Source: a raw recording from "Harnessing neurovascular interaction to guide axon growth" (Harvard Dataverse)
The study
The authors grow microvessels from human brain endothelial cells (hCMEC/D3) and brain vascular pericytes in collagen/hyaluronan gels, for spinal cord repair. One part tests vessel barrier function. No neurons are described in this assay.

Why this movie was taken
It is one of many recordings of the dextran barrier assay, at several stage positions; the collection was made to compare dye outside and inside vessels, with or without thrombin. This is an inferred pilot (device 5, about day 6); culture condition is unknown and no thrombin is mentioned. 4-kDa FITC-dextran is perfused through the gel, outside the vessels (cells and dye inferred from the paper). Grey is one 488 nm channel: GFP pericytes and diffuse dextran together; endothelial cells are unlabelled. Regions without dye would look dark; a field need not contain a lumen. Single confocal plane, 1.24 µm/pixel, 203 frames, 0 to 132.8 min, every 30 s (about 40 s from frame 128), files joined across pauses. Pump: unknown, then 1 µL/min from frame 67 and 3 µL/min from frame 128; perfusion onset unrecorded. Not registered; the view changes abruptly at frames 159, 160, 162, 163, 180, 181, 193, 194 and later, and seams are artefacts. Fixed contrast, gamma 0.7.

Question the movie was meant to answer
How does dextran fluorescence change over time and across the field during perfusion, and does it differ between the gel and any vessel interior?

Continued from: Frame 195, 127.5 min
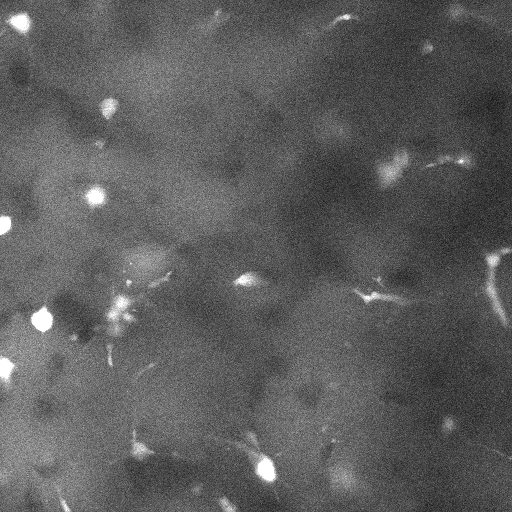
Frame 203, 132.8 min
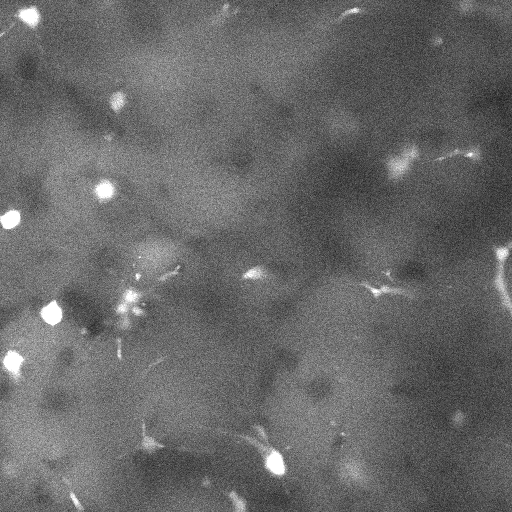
Dextran filling slows and levels off at the end of the recording. The left half gains less than a tenth and is flat from about 130 min, while the right gains about a third before it too flattens near 131 min. The right is therefore catching up, though the band right of centre is still dimmer, so tracer has not evened out across this plane or part of that band is shaded.

The dark patch beside the bright left-edge pericyte and the diagonal band at the upper left still hold about half to two thirds of the nearby gel's brightness, and the small rounded pockets persist. The pocket above the large branched pericyte stands out more sharply. Unlabelled cells probably explain the cell-sized pockets; the patch or band could be a lumen, but neither has an identified wall, so the movie gives no measure of vessel tightness.

The pericytes move together, rightward and upward, by about 14 µm, carrying much of the space beside the curved right-edge cell out of view. With their arrangement preserved, gel or stage drift is likelier than migration. A depth change affects only the lower half at 128.2 min and is undone by 128.9 min, so the cells it swapped had not moved.

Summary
In this brain-microvessel culture, pericytes sit anchored in a collagen/hyaluronan gel with unlabelled endothelial cells, and 4-kDa dextran should permeate the matrix but be slowed by an intact endothelium. Dextran began to arrive early: the gel background rose from about 16 min, first at the right, and had roughly doubled by 36 min, before the recorded switch to 1 µL/min. It then filled slowly and steadily at both 1 and 3 µL/min, with no jump at either switch. From about 120 min the gel brightened roughly ten times faster, starting at the left and reaching the right some four minutes later, then levelled off by about 131 min. Two neighbouring fields show the same early rise and late surge. As the matrix brightened, dark pockets, a patch and a diagonal band emerged, probably because cells or lumens exclude dye.

The pericytes kept their arrangement and drifted together, so they did not migrate. Many fine processes thinned, beaded and broke into spots with their tips in place. Focal drift and lost contrast contribute, but real fragmentation is likely in some. The abrupt swaps of cells were imaging excursions.

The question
Partly. Dextran rose unevenly in the gel without a sharp front. Against 0.0 min, gel brightness was about 2 times higher at 36.2 min, 5 times at 81.5, 7 times at 104.5 and 18 times at 132.8 min. The right led at first, the left later. The band right of centre kept a nearly fixed share of the left's brightness for long stretches, so shading may explain part of it. Most pericyte bodies did not brighten in parallel, which argues against a gain change. Small baseline steps, drift, pauses of up to nine minutes that the frame labels ignore, and shared GFP signal limit the rates, and pump effects cannot be separated from elapsed time.

The gel-versus-lumen comparison is not answered. The space beside the curved right-edge pericyte filled early and became lighter than nearby gel, so it is not a sealed lumen. The dark patch brightened in step with the gel at about half its level, but no endothelial wall is identified, so neither permeability nor a thrombin effect can be judged.

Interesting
1. Dye-excluding spaces persist to the end, including a patch about 50 µm across beside a bright left pericyte and a diagonal band about 40 µm wide, along whose edge a pericyte process once ran. Exclusion is probable; a sealed lumen is only possible, and unlabelled cells probably explain the small pockets. CD31 staining with z-stacks and a second, lumen-perfused dye would distinguish them.

2. Pericyte processes bead and break up in place. The branched cell's lower arm goes from smooth to a row of spots with its tip fixed, one hazy left cell resolves into bright clumps, and neighbouring fields show similar beading. Stress from light or handling is possible; confidence is moderate that beading is real, low for its cause. Registered z-stacks with a viability dye, alongside unperfused and low-light controls, would test it.

3. The gel fills fastest about 40 minutes after the change to 3 µL/min, across three fields at once. A delayed pulse from the supply or a new flow path could cause this; confidence is high for the timing, low for cause. Recorded inlet concentration, photobleaching recovery (FRAP) of dextran at several sites and matrix reflectance imaging would help separate these.

